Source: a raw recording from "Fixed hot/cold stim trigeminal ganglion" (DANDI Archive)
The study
Larval zebrafish expressing a nuclear calcium indicator in neurons are imaged by two-photon microscopy while flowing water is warmed and cooled in a fixed sequence. The trigeminal ganglion holds the somatosensory neurons of the head.

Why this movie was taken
It is one of several planes per fish, each with its own run, and was not chosen for what it shows. Fish 48, 6 days post fertilisation, nac -/-; Elavl3-H2B:GCaMP6s (neuronal nuclei brighten as calcium rises); the file name says 'vglut', possibly a second label. One panel, plane index 4, aimed at the trigeminal ganglion; neighbouring brain and ganglia may be included, and nothing is labelled. 0-1073 s, 198 frames, 5.4 s averaged per frame, so brief events are blurred; 0.434 µm pixels, smoothed, fixed contrast, possibly rotated or mirrored. No motion or bleaching correction: sideways or depth shifts can mimic activity. Water (°C): 24.7 at 0 s, 24.0 at 34 s, 19.2 at 80 s, 24.8 at 106 s, 24.6 at 139 s, 30.5 at 174 s, 29.0 at 196 s, 33.1 at 233 s, 31.9 at 318 s, 19.4 at 419 s, 18.3 at 500 s, 24.8 at 546 s, 25.2 at 625 s, 31.6 at 669 s, 31.8 at 736 s, 25.7 at 811 s, 24.3 at 873 s, 19.0 at 925 s, 18.3 at 974 s, 28.2 at 1027 s, 25.8 at 1054 s, 30.5 at 1073 s.

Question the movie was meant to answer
Does nuclear calcium fluorescence in this plane change with water temperature, and if so in which cells and when?

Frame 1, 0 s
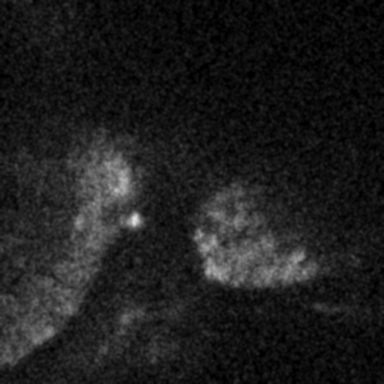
The compact, sharply bordered cluster of neurons standing apart from the other tissue is probably the trigeminal ganglion, and the long band of packed nuclei beside it is probably the edge of the brain; neither is labelled, so both are inferences from shape and position. Trigeminal neurons send one branch into the skin of the head and another into the hindbrain. In other work, thermosensitive TRP channels in such endings open on heating or cooling, the neuron depolarises and fires, and calcium entering through voltage-gated channels spreads into the nucleus. There H2B-GCaMP6s reports it with a lag of seconds, so spikes appear as slow, smoothed brightening. The warming and cooling sequence asks which neurons follow heat, cold or the change itself, and whether brain neurons follow them.

At 24.7 °C, before the first cooling, the ganglion shows moderate, uneven fluorescence, brightest along one margin and dimmer in the opposite part, where nuclei may express less indicator or lie partly out of plane. One small, very bright spot next to the brain band could be an active neuron or a strongly expressing cell. A single frame cannot separate calcium from expression, so this is the baseline for what follows.

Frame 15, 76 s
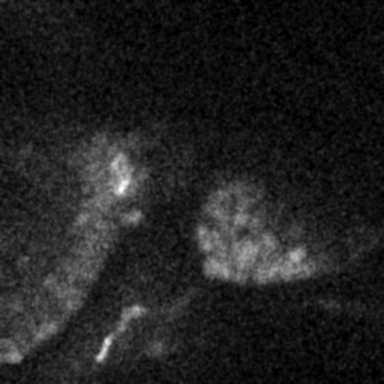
The ganglion shows no clear shared response as the water cools from about 24 °C toward 19 °C. Its nuclei stay moderately bright, and their pattern changes only gradually, which could reflect a small depth shift as easily as calcium.

The thin, bent structure between brain and ganglion brightens from about 27-33 s, before most of the cooling, and stays bright. Because H2B confines the indicator to nuclei, this shape is unlikely to be neuronal calcium. It is more probably a nerve fibre carrying the possible second label, or an autofluorescent cell, drifting into focus.

The bright spot beside the brain stays high to 38 s, then fades through 65 and 76 s. That fits a neuron losing calcium as cooling suppresses its firing, but also a nucleus leaving the plane. A patch at the nearby end of the brain band brightens modestly at 44 and 54 s, falls back, then brightens strongly at 76 s, near the coldest water. Intermittent firing that grows with cooling would look like this, so it is the best candidate for a cooling response, though it needs to recur in later coolings.

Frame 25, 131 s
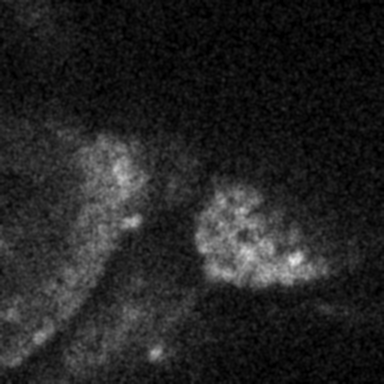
The tissue has probably shifted in depth as the water rewarms from about 19 to 24.8 °C, so little here can be read as firing. The bent structure fades at 87 and 93 s and is nearly gone by 103 s, which supports the earlier view that it is not neuronal calcium.

The patch at the end of the brain band dims over the same period. Falling calcium in cold-activated neurons would look like this, but the parallel fading makes focus drift equally plausible, so the 76 s note rated it too highly as a cooling response.

From 114 s the ganglion neurons brighten, most clearly one near the tapered end and a group in the centre, after the water is back near 25 °C. Warming could be driving these cells, but their pattern and gaps also change, and a round cell outside the ganglion brightens too. A response therefore needs to recur with the larger warming to come.

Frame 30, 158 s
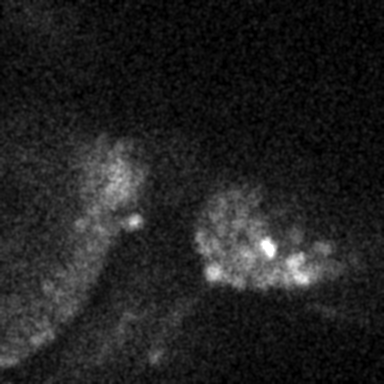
A few ganglion neurons have probably begun firing as the water warms, on course from 24.6 °C at 139 s to 30.5 °C at 174 s. Until 153 s the ganglion only dims slowly, including the cell near the tapered end that brightened after the first cooling. At 158 s one nucleus beside the central gap, previously moderate, becomes far brighter than its neighbours. Another at the margin facing the brain and one or two near the tapered end brighten with it.

Because these cells are scattered and brighten within a frame while most of the ganglion stays flat or dims, calcium entry explains them better than depth drift alone, though some drift probably persists. In other work, zebrafish Trpv1 in a subset of trigeminal neurons opens above about 25 °C, so heat-gated channels are plausible here; whether the cells follow absolute heat or the rise needs the coming hold. The brain band shows no comparable response; the spot beside it brightens slightly at 158 s, too little to interpret.

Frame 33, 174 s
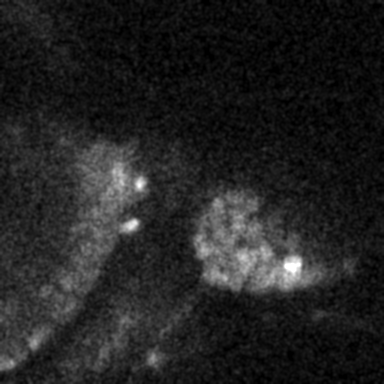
One ganglion neuron near the tapered end is probably responding to warming. Its nucleus brightens strongly by 163 s and stays bright as the water reaches 30.5 °C at 174 s, as sustained firing through heat-gated channels would produce. At 131 s the surrounding nuclei were arranged much as they are at 174 s, yet this position was dimmer, so depth alone is a poor explanation.

The nucleus beside the central gap and the one on the margin facing the brain fall almost to their neighbours' level by 163 s. The ganglion jumped sideways by about 1 µm at 158 s and partly returned by 163 s, so the fish probably moved. The nuclear pattern at 163 s closely matches that at 153 s, so the plane itself is little changed, and a short burst of firing, to heat or to the movement, is plausible. A quick loss is less surprising in warm water, because purified GCaMP6s loses its signal with a half-time below 1 s at 20 °C and two to five times faster at 37 °C (PMC5138832), although nuclear calcium clears more slowly.

The spot beside the brain brightens at 163 s and persists. A second, at the outer edge of the band, emerges faintly at 169 s and is bright by 174 s. This later rise could be warm-evoked firing or continued drift. Most of the ganglion shows no clear shared rise.

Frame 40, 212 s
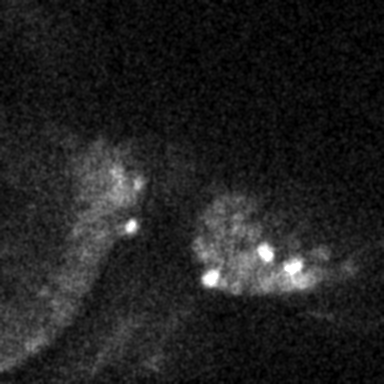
Several ganglion neurons probably fire as the water warms again from 29.0 °C at 196 s to 32.9 °C at 218 s. Until 207 s the tapered-end neuron slowly dims, first as the water slips from 30.5 °C. That gradual decline fits falling nuclear calcium, so it strengthens the case for a heat-driven cell.

At 212 s this neuron brightens again. Two others, one at the corner facing the brain and one between the central gap and the tapered end, go from unremarkable to very bright within one frame, and a fainter nucleus at the tip of the tapered end rises with them. The same positions brightened at 158 s, also during warming. Apart from these cells, the ganglion's nuclei keep their brightness and arrangement, so a depth shift would have to expose only these few. Synchronous calcium entry is more likely, through heat-gated channels or because heat provoked a movement that these somatosensory neurons felt.

Of the two spots beside the brain, one stays bright throughout. The outer one dims only partly from 174 s, stays well above its earlier level, dips at 207 s and recovers at 212 s, so both could share a heat response.

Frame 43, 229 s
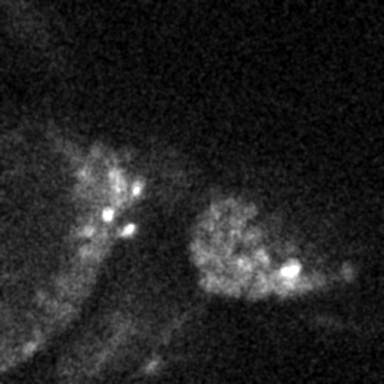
The ganglion probably holds one neuron firing steadily as the water nears 33 °C, while others fire in synchronous bursts. The tapered-end nucleus stays bright at every time point, though at the display limit, so small changes in its calcium cannot be seen.

The corner neuron and the one between the central gap and the tapered end behave differently: both are bright at 212 s, at baseline by 218 s, back at 223 s and lost again at 229 s, the gap-side cell slightly more slowly. The tip nucleus of the tapered end follows them. The rest of the ganglion changes little between these frames, so repeated short bursts explain the blinking better than tissue moving in and out of the plane. The loss within about 5 s is fast for a nuclear signal, but this water is the warmest so far and the indicator unbinds faster when warm. A common input would explain the synchrony, such as heat reaching them together or the fish's own movements.

Beside the brain, the long-standing spot persists and others at the band's end brighten gradually, a plausible warm-evoked calcium rise. Another nucleus within the band becomes very bright abruptly at 229 s, as the two ganglion cells fall, so it does not burst with them.

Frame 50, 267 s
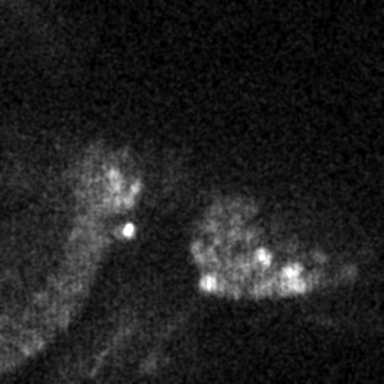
The heat hold brings another synchronous burst in the ganglion, although the water stays near 32-33 °C. The corner neuron rises at 251 s, drops at 256 s, climbs again at 261 s and is bright at 267 s, when the cell between the central gap and the tapered end and two nuclei near the tapered end join it. No rapid warming accompanies this, so the burst does not need a temperature rise. The other nuclei keep their arrangement at 267 s, so firing explains it better than a depth shift. Sustained heat could trigger it at intervals, or movements of the fish could.

The tapered-end nucleus stays very bright through 251 s, then dims slightly. A second bright nucleus lies directly beside it, already clear at 240 s and again at 267 s, so the steady signal may not come from one neuron alone. The dimming could be adaptation of a heat-driven neuron, but also slow drift, because the ganglion as a whole dims a little over the same period.

Beside the brain, the nucleus that appeared at 229 s is back near its baseline by 234 s, as a brief burst would leave it. The band-end spots fade gradually from 251 s, while the long-standing spot persists, so they share no sustained heat response.

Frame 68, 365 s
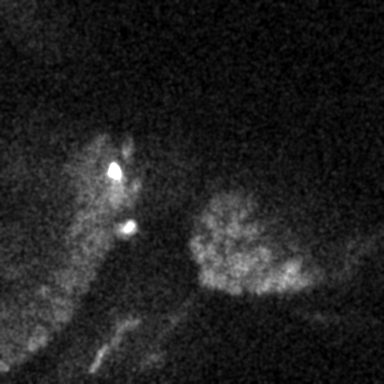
The ganglion neurons show no clear response as cooling begins from about 32 °C after 318 s; no nucleus brightens. The corner neuron and the one between the central gap and the tapered end are dim by 283 s and stay so, so heat alone does not keep them bright. The tapered-end nucleus fades substantially by 316 s, with the water still near 32 °C, so it does not simply track absolute temperature. Adaptation of a heat-gated neuron or depth drift could explain this.

At the brain band's end, one nucleus brightens by 300 s and climbs to its highest level by 365 s. Gradual calcium accumulation is plausible, but its rise starts before the cooling, so cold cannot be the initial trigger. The bent structure sharpens again by 365 s and a faint patch emerges beside the band end, much as the bent structure appeared around the first cooling. That favours tissue shifting in depth, possibly with temperature, as at least part of the cause. The long-standing spot persists throughout.

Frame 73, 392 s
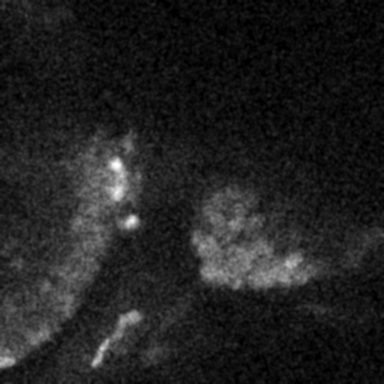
The ganglion neurons still show no clear shared calcium response as the water cools from about 32 °C toward 19 °C. No nucleus brightens well above its neighbours. The ganglion slides sideways by about 4 µm between 332 and 392 s, but its mosaic of nuclei and gaps is largely preserved, so the movement is mostly within the plane here.

The brain band's end changes most. A nucleus about 11 µm from the persistently bright one brightens at 387 s and stays bright at 392 s, when the first dims abruptly. Cold-driven firing is plausible for the newcomer, because it lies, relative to the ganglion, where the patch brightened during the first cooling. The first nucleus cannot be following cold, as it was bright in the heat. The bent structure again becomes brighter and thicker, as it did in the first cooling. Thermal movement of the tissue may therefore repeat with each cooling and could still mimic a cold response in the band, where depth is harder to judge. The long-standing spot beside the brain dims modestly but persists, with no clear cooling response.

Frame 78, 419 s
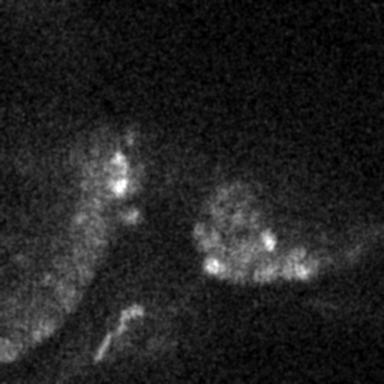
The ganglion's recurring pair of bright neurons fires near the coldest water, so heat-gated firing cannot explain all their activity. Through 409 s the ganglion stays nearly flat as cooling nears 19.4 °C. At 414 s the corner neuron and the one between the central gap and the tapered end become very bright within one frame, with a smaller rise at the tapered end, and both are only slightly dimmer at 419 s.

The other nuclei neither dim nor rearrange, so calcium entry is more likely than a depth shift. The signal also outlasts the earlier bursts in hot water, which were mostly gone within one frame, as expected of an indicator and of calcium clearance that slow with cold. The pair could be bursting to cold, to temperature change or to the fish's own movement, as some somatosensory neurons do. Because they fire in both heat and cold, a movement or mixed-sensory input deserves weight.

At the brain band's end, the nucleus bright during the heat dims gradually with fluctuations. The newcomer is near its surroundings by 403 s but returns sharply at 419 s, in the coldest water. Its flicker does not follow the smooth cooling, though intermittent firing in the cold remains possible. The long-standing spot fades steadily from 403 s to 419 s.

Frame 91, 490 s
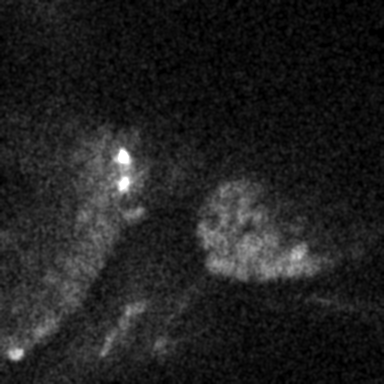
The ganglion shows no sustained cold response as the water stays near 18-19 °C. The corner neuron and the one between the central gap and the tapered end lose their signal over about 10-15 s and are close to their neighbours' level by 436 s, where they stay. This graded decline looks like calcium clearing in cold cells and supports firing as the source. Maintained cold does not keep them active, so the burst was a brief response to cooling, to movement or to something unseen. A nucleus near the tapered end brightens modestly from 463 s, too little to call firing.

The stronger change is at the brain band's end. The two bright nuclei fade by 441-452 s, then one climbs from 458-468 s and is very bright by 474 s; the other follows abruptly at 485-490 s. The ganglion's pattern changes little meanwhile, so calcium entry is the likelier source. Because temperature is nearly steady, this could be spontaneous or delayed cold-related activity. The second of these lies where the band brightened near the coldest water before, so a cold-favoured neuron is possible. A third nucleus, at the opposite end of the visible band, also becomes bright and compact by 490 s. Faint fibre-like streaks beside the ganglion emerge after 419 s, so some depth drift persists.

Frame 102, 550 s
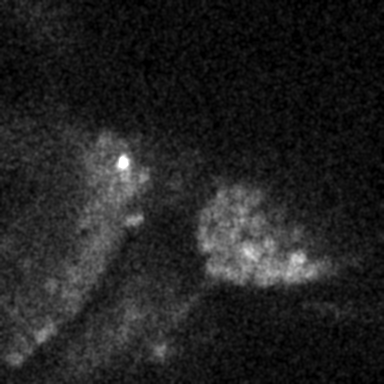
The ganglion's neurons brighten together as the water rewarms from about 18 °C at 500 s to 24.8 °C at 546 s, probably more from a depth shift than from firing. The ganglion stays nearly flat through 528 s; then a central group and a nucleus near the tapered end brighten at 539 s and further at 550 s. The whole ganglion rises with them, by a smaller amount, as does a round cell outside it, and the pattern of nuclei returns to the one seen after the first cooling. The bent structure fades from 512 s and is gone by 528 s, as it did during that first rewarming, and the tissue shifts sideways. Thermal movement therefore recurs and probably brings brighter nuclei into the plane. Firing to warming or to release from cold cannot be excluded in the central cells.

At the brain band's end, one bright nucleus dims at 523 s and is lost by 528 s, as the water passes about 22 °C; the other drops sharply at 539 s but returns by 550 s, so warming does not simply silence both. The nucleus at the opposite end of the band is already dim by 501 s, while the water is still cold, which argues against a sustained cold response there.

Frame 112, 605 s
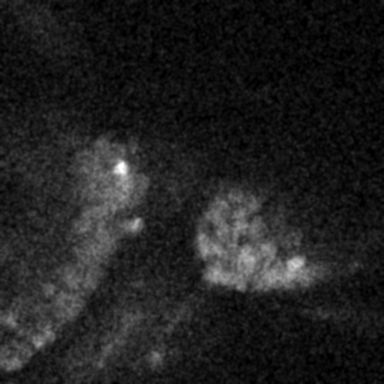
The ganglion neurons show no new response while the water holds near 25 °C. The central group and the neuron near the tapered end, which brightened during rewarming, stay above their neighbours, with the central group sagging slowly as the whole ganglion and the round cell outside it dim slightly. A brief response to warming or to release from cold should decay within this minute, as H2B-GCaMP6s normally clears within several seconds once firing stops. Tonic firing at this temperature is possible, but a plane that has settled on brighter nuclei fits the shared, slow change better.

At the brain band's end, the very bright nucleus falls sharply by 561 s, stays only moderately bright through 599 s and rises again at 605 s. Steady water makes a thermal trigger unlikely. The ganglion's mosaic of nuclei and gaps stays the same across this rise, so spontaneous firing is more likely than a return to focus, though the band's own depth is not tested by the ganglion. The long-standing spot beside the brain persists.

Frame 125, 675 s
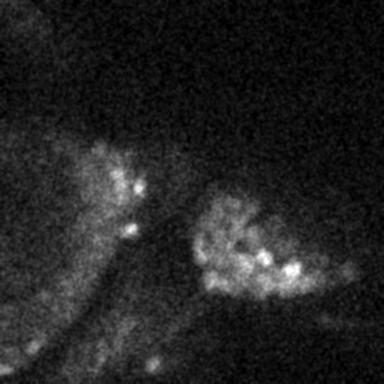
The ganglion's recurring pair of neurons fires again as the water warms from 25.2 °C at 625 s to 31.6 °C at 669 s. The ganglion is flat through 637 s. At 643 s, near 28 °C, the corner neuron and the one between the central gap and the tapered end far outshine their neighbours, and nuclei near and at the tip of the tapered end rise with them. The gap-side cell still glows at 648 s and both are at baseline by 654 s. A second burst at 664 s is strong in the gap-side cell and weaker in the corner cell, and the gap-side cell is bright once more at 675 s.

The ganglion jumps sideways by about 1 µm at 643 s and returns at once, so the fish probably moved, and heat, the movement or both could have driven the burst. The later bursts come without such a jump while the other nuclei hold their arrangement, which makes calcium entry the better reading.

Beside the brain, the long-standing spot brightens by 654 s and a nucleus at the band's outer edge by 664-675 s, while the bright band-end nucleus fades from 643 s. The first warming brought a similar sequence, which strengthens the case for warm-evoked firing, though thermal movement could repeat too. The tapered-end neuron brightens at 675 s, once the water is above 31 °C; the coming hold will test whether it lasts.

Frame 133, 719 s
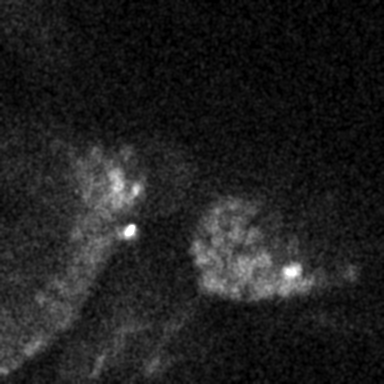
The ganglion's tapered-end neuron is now the best candidate for a sustained heat-driven cell: its nucleus stays very bright for about 45 s while the water holds near 31.7 °C. A bright nucleus at this position also accompanied the first heating, and steady firing through heat-gated channels would explain both. In cold frames where the surrounding nuclei have the same arrangement, this nucleus is much dimmer, so high expression in a favourable plane is not enough.

The neuron between the central gap and the tapered end peaks at 681 s, is lost by 686 s, bursts again at 708-714 s and is back at baseline at 719 s. The corner neuron barely joins at 681 s but becomes very bright at 708 s and halves by 714 s. The heat is steady, so temperature alone cannot set this rhythm; repeated bursts, perhaps with the fish's own movements, fit better. The two cells usually share these bursts but their sizes vary independently, as partly shared input would allow. The ganglion neither jumps nor changes its pattern at 681 or 708 s.

Beside the brain, the long-standing spot brightens through 703 s and stays high, while the outer-edge nucleus fades after 686 s but remains well above its cool-water level. Sustained warm-evoked calcium is plausible in the first and partial adaptation in the second, but a round cell outside the ganglion also fades and streaks sharpen, so drift continues.

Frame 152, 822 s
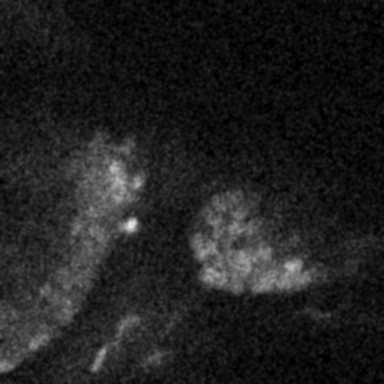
The ganglion's recurring pair fires once more before cooling takes hold: at 741 s, with the water still near 31.5 °C, the cell between the central gap and the tapered end becomes very bright and the corner neuron rises with it, and both are near baseline by 746-752 s. Surrounding nuclei stay in place, so a short burst of calcium is the best reading. No later burst follows as the water cools to 25 °C.

The tapered-end neuron probably loses calcium, its nucleus fading from about 741 s to near its neighbours' level by 784 s. The water falls from 31.8 °C at 736 s to 29.8 °C at 771 s and 25.7 °C at 811 s, so the decline accompanies the first few degrees of cooling and fits reduced heat drive. Adaptation remains possible, because this nucleus also faded during the first heat hold before any cooling. It remains modestly bright at 822 s, so basal firing or strong expression may contribute.

The long-standing spot beside the brain stays very bright through 795 s, then dims by 806 s and further by 822 s. Having brightened with warming, it could be a heat-excited neuron that falls silent more slowly. However, the field shifts and streaks sharpen, so depth drift may contribute. The nucleus at the band's outer edge peaks at 735 s, then fades.

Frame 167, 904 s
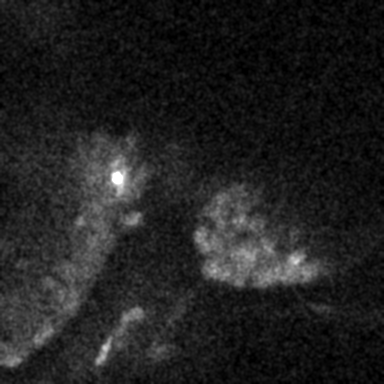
A neuron at the brain band's end probably fires in separate bursts while the ganglion stays quiet. Its nucleus is unremarkable through 850 s, extremely bright at 861 s, back near its neighbours' level at 877 and 893 s, and extremely bright again at 904 s. Loss within about 16 s is compatible with H2B-GCaMP6s decay. The bent structure is faint at the first peak but strong at the second, so one recurring depth shift does not easily explain both; brief movements still could. The first peak falls near 24-25 °C and the second probably during cooling toward 19.0 °C at 925 s, so spontaneous firing fits better than a cold response.

The long-standing spot beside the brain dims further by 839 s and is weakest at 904 s, as a neuron losing heat drive might be. But it was very bright at 24.7 °C at the start, so the 822 s note's heat-excited reading is incomplete; drift or changing excitability may contribute.

The ganglion's tapered-end neuron stays modestly bright, and no ganglion neuron clearly responds.

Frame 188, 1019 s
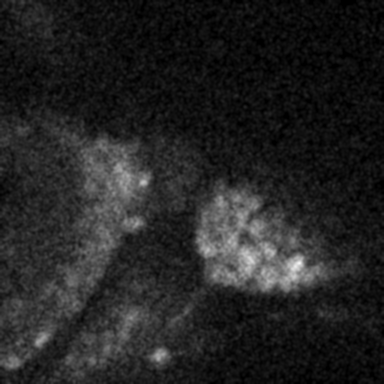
One ganglion neuron probably fires briefly as the water rewarms from 18.3 °C at 974 s toward 28.2 °C at 1027 s. Its nucleus, between the central gap and the tapered end, becomes very bright at 1002 s, near 26 °C, and the nucleus at the tip of the tapered end rises with it, while the corner neuron barely changes. The ganglion shifts slightly sideways and back at the same moment, so the fish may have moved, but the signal declines over the next frame while the tissue keeps most of its pattern, as calcium clearing would.

At 1019 s the central and tapered-end neurons brighten for a third time after cooling. A round cell outside the ganglion and the ganglion as a whole brighten with them, so a depth shift is the likelier cause. The bent structure already fades at 959 s, in cold water, so this drift does not simply follow warming.

At the brain band's end, one nucleus stays extremely bright through 920 s, and a neighbour flares at 931-942 s, at 959-970 s and again at 986-991 s, falling back between, then stays quiet once the water passes about 25 °C. Flares at a site that was also active in both earlier coolings suggest a neuron that fires in bursts favoured by cold, although spontaneous bursting could coincide. The long-standing spot stays dim, with no heat response yet.

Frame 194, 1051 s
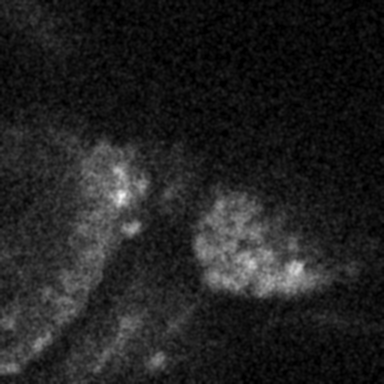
The ganglion gives no clear new response to this brief warming, which reaches 28.2 °C at 1027 s and slips to 25.8 °C by 1054 s. The tapered-end neuron stays bright throughout, so continued firing is possible, but its brightness does not clearly follow the small rise and fall. The central neurons hold until about 1046 s, then lose some brightness as the ganglion's mosaic blurs at 1051 s. The round cell outside the ganglion dims too, and a faint patch beside the band end emerges, so depth shift explains this softening at least as well as falling calcium.

At the brain band's end, two neighbouring nuclei climb from about 1040 s and one is very bright by 1051 s, after the warm peak. Calcium entry is plausible, but this region has flared at several temperatures, so spontaneous firing fits better than a thermal response. The outer-edge nucleus is bright to 1029 s, then flickers. The long-standing spot recovers modestly after a dip at 1029 s, too little to show that heat excites it.

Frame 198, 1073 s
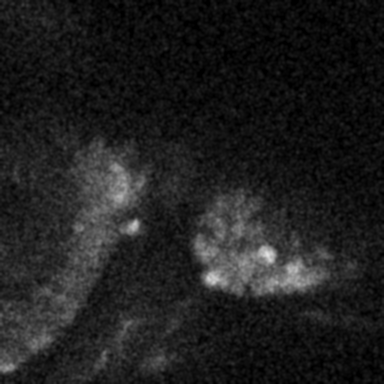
The ganglion's recurring pair probably fires again as the water warms from 25.8 °C at 1054 s to 30.5 °C at 1073 s. The corner neuron and the one between the central gap and the tapered end are unremarkable through 1068 s, then brighten clearly within one frame, together with the tip of the tapered end, while most neighbouring nuclei change little. Both also fired during the three earlier warmings to about 30 °C or more, so brief firing linked to rising heat is well supported. Their bursts near 19 °C and during steady heat mean that heat is not the only trigger, and movement-evoked firing remains possible. The recording ends before decay can be seen.

The tapered-end neuron dims through 1068 s as the water has only just passed 28 °C, and barely recovers at 1073 s. This does not count strongly against a heat-driven cell, because in the preceding long warming it brightened only after the water had been above about 31 °C, which is not reached here. The spot beside the brain brightens from 1068 s, plausibly with warming, whereas the band-end nucleus drops at 1062 s. The round cell outside the ganglion also fades, so drift continues.

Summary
Trigeminal neurons carry temperature signals from the head skin to the hindbrain. In other work, heat-gated TRP channels depolarise some of them, and the calcium that follows brightens H2B-GCaMP6s nuclei. In the presumed ganglion, most neurons showed no clear response. A corner neuron and one between the central gap and the tapered end fired brief, mostly joint bursts: during warming (158, 212, 223, 643, 664 and 1073 s), in steady heat (267, 708 s), at 741 s as cooling began, and near 19 °C (414-419 s). Other nuclei kept their arrangement in most bursts, so calcium is likelier than a depth shift; at 158, 643 and 1002 s the tissue also jumped by about 1 µm, so the fish probably moved. A tapered-end nucleus stayed bright during both long heatings and faded in the first hold or with cooling. At the end of the presumed brain band, one nucleus flared mainly in cold water, while others flared at many temperatures. The tissue slid by about 9 µm with temperature, about 20 s late, and depth changes probably explain the shared brightening of central ganglion nuclei after each cooling.

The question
Yes, in a few cells. The tapered-end neuron is the best sustained heat candidate: in all 32 hot time points that could be matched to cold ones by an unchanged pattern of surrounding nuclei, it was brighter in the heat. The corner and gap-side neurons fire in bursts that favour warming but are not specific to it, as 414 s shows. I saw no cold-activated ganglion neuron in this plane. In the brain, one band-end nucleus was bright in about 45% of time points below 22 °C and in none above 29 °C; two spots beside the band brightened in both long heatings. Uncorrected depth movement, tied to temperature, leaves the band and the spots less certain than the ganglion, because their own depth could not be checked.

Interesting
1. The corner and gap-side neurons burst together with nuclei near the tapered end, and the signal fades within about 5 s in hot water but over 10-15 s at 19 °C, as calcium clearance and an indicator that slows with cold would predict (PMC5138832). In a separate recording of another plane of this fish, a larger group of ganglion neurons bursts in the same synchronous way at 158, 212, 234, 267-272, 659 and 1013 s, and also at 5, 82 and 321 s. They could share touch or movement input that heat often provokes. Moderate to high confidence in firing, low in cause. Tail tracking with heat and touch given separately, and Trpv1 loss, would test this.

2. One band-end nucleus flared in all three coolings (76-82, 387-392 with 419-425 and 485-517, and 931-991 s) but also at 1051-1057 s near 26 °C. It could be a brain neuron that bursts more in the cold. Low to moderate confidence, because thermal movement repeats too. Repeated coolings with a calcium-insensitive nuclear label and registration to a brain atlas would test this.

3. The isolated spot beside the brain brightens in both long heatings and dims with a delay on cooling, yet is also bright at 0 s in 24.7 °C water. It could be a slowly heat-driven neuron, but tissue displacement follows temperature with a similar delay. Low confidence. Volumetric imaging and repeated heating from one baseline would separate these.

